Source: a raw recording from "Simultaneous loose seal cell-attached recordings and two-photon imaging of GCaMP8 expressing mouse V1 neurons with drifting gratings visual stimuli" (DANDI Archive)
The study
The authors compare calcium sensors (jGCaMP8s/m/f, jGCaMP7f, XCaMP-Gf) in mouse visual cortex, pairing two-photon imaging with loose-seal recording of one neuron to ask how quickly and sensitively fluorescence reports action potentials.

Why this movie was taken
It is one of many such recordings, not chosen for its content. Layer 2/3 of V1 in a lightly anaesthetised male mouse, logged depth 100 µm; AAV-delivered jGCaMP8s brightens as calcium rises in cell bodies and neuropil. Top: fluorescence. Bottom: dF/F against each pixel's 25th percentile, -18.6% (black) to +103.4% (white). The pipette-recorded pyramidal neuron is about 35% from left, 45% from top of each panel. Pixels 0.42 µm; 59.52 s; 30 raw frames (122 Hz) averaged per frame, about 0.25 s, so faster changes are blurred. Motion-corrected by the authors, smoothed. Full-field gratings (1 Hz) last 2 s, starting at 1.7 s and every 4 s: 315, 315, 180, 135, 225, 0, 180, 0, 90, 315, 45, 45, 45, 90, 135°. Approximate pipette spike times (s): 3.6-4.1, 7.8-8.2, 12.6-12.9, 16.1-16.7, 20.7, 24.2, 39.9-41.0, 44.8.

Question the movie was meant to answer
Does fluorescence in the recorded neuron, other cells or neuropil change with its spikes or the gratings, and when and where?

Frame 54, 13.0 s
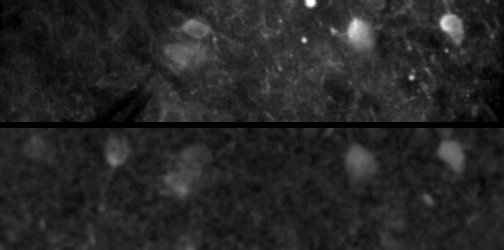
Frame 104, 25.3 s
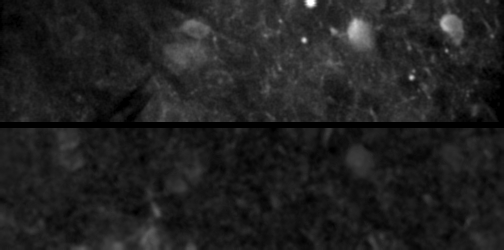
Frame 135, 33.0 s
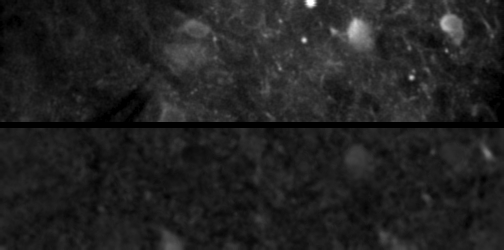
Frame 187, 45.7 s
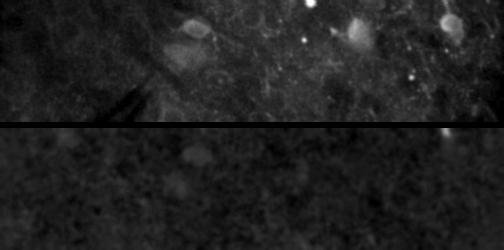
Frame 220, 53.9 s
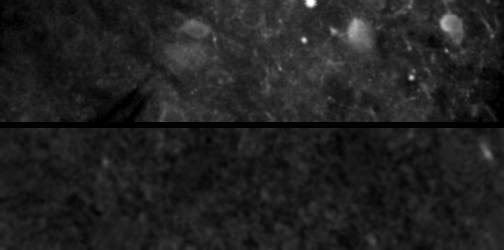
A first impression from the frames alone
The small neuron appears to fall below its own baseline during 0°/180° gratings and post-offset surges. The soma is a dark hole in dF/F at 10.1 and 11.8 s (180°), 23.6 s (0°), 32.2 s (after 0°) and 52.6 s (after 45°). At several of these times, clearly at 32.2 s, its rim also looks dimmer in the raw fluorescence panel, so the hole may be a real drop and not just neuropil brightening around it. The same cell is raised at 3.0 and 6.6 s (315°), at 15.2 s (135°, same orientation), and in quiet periods at 40.6 and 49.2 s, when neurites leaving it are also visible. Inference: it fires tonically at rest, is driven by the 135°/315° axis, and is actively inhibited by other orientations or by the surge. Notes say only that it stays darker than its surroundings.

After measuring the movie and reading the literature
Dark cell mostly reflects brightening surroundings, not inhibition
A small neuron that looks like a dark hole at five moments is, at three of them, no dimmer than its own baseline and merely fails to brighten with its surroundings; at the other two it is about 6% dimmer, near its level before the first stimulus, and a small extra dip after two 0° gratings is left unexplained.

Not tested first: this cell was not patched, so firing, inhibition and cell type are unknown, and the excerpt has only two 0° trials.

A small oval neuron above the recorded cell turns into a dark hole in dF/F at all five named times. Does its calcium fall, or do its surroundings rise? In raw units the soma is at or above its own 25th percentile in three of five holes (10.1, 32.2 and 52.6 s: +9.1, +0.6 and +3.9%) while neuropil is up 21-24%. In the other two (11.8 and 23.6 s) it is about 6% below that percentile, but within about 1% of the median before the first grating. The percentile baseline and fixed scale therefore make most of the hole. The lowest raw frame precedes any stimulus, although neuropil is lowest then too.

The 0°/180° gratings do not reliably lower the cell: raw changes are -99, -3, +39 and +49, and the one clear fall starts from a level raised by two 315° gratings. With full neuropil subtraction all four become negative, so this depends on the correction. The image neither shifts nor defocuses.

The positive half of the reading holds. Five of five 135°/315° trials raise the soma, more than the other ten (p 0.003), and 90° also drives it. That is ordinary orientation bias. The frame at 40.6 s follows a 315° grating and is not quiet.

What counts against a pure display effect is a dip after both 0° gratings. The soma is 50-70 units under the value expected for its neuropil, raw fluorescence then reaches 721-738, 5-7% below the pre-stimulus median, and fixed bright spots are not dim to match. Allowing for any repeated direction, p is 0.037. No ROI of 60 in the five other movies does this, nor do the other eight here. But it is two trials, found after looking, missing after both 180° gratings, and its depth depends on a linear neuropil model.

Holes themselves appear in eight of nine ROIs here and seven of 60 elsewhere: common in this recording, uncommon in others.

The source paper corrects for strong jGCaMP8 neuropil and tests only increases. Stronger neuropil than somata under light anaesthesia is published (PMC5519560). The nearest suppression result, PMC7591255, concerns VIP cells lowered by gratings of all directions, unlike this cell. I rate the headline claim mainly as contrast with neuropil. The two-trial dip in one cell is a weak lead; its cause is untested.

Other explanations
1. Brief real fall in ongoing activity after 0° gratings, by inhibition or loss of drive (about 20-25%). For: 2 of 2 trials, both neuropil references, p 0.037 for any repeated direction, 0 of 60 ROIs elsewhere. Against: n = 2, direction chosen after looking, 0 of 2 after 180° (same orientation), size depends on a linear neuropil model; with a strict 5% envelope and far neuropil no frame passes 2 SD.
2. Active inhibition by all 0°/180° gratings (under 5%). Against: raw changes -3, +39, +49 in 3 of 4 trials. For: all four are negative at subtraction 1.0.
3. Focus, motion or light change (under 3%). Against: checks.
4. VIP-like suppressed-by-contrast cell. An oval soma and beaded neurite suit an interneuron, but 5 of 5 135°/315° trials excite it. Type cannot be tested here.
5. Bleaching: cannot make the holes; the lowest raw frame is at 1.5 s.

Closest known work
Nearest: PMC7591255 (opened, passages): VIP cells in mouse V1 suppressed below baseline by high-contrast full-field gratings of all directions, attributed to high spontaneous activity. Same: a grating-linked fall below baseline. Differs: identified cells without AAV jGCaMP8s, all directions, during the grating; here one unidentified cell, driven on one axis, dipping after 0° offset. What would be left as new is only that two-trial dip.
PMC5519560 (opened, passages): V1 neuropil responses to gratings stronger and more reliable than nearby somata, and stronger under light anaesthesia. Same: why a soma can look dark. Differs: OGB/GCaMP6s; no dF/F holes in the passages read.
PMC6098074 (opened, passages): calretinin cells less orientation-selective; no baseline falls in the passages read.
PMC10060165 (opened, passages): source paper.
PMC7043888, PMC5946730: search abstracts only, not opened.

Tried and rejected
Tests that cannot be run, stated first: the full recording's other 0° trials, the cell's own spikes or inhibition, and its type.
Neuropil subtraction at 0, 0.4, 0.7 and 1.0: the axis preference survives all; below-floor excursions grow with the factor, so subtraction alone is not relied on.
Quantile envelopes at 0.05-0.5: 0° offsets are the lowest in 9 of 10 settings, but how many frames pass 2 SD depends strongly on the quantile (none to dozens).
Decay fits after 315° gave time constants of 2-5 s and unstable floors; no proof of tonic firing.
Motion and focus rejected. Automatic ROIs include bright spots, so ROI counts are approximate.
Averaging and display: 30-frame averaging blurs but cannot create a 1 s dip; the 25th-percentile baseline and fixed dF/F scale do create the hole where raw F is unchanged. The 60 s excerpt limits 0° to two trials.

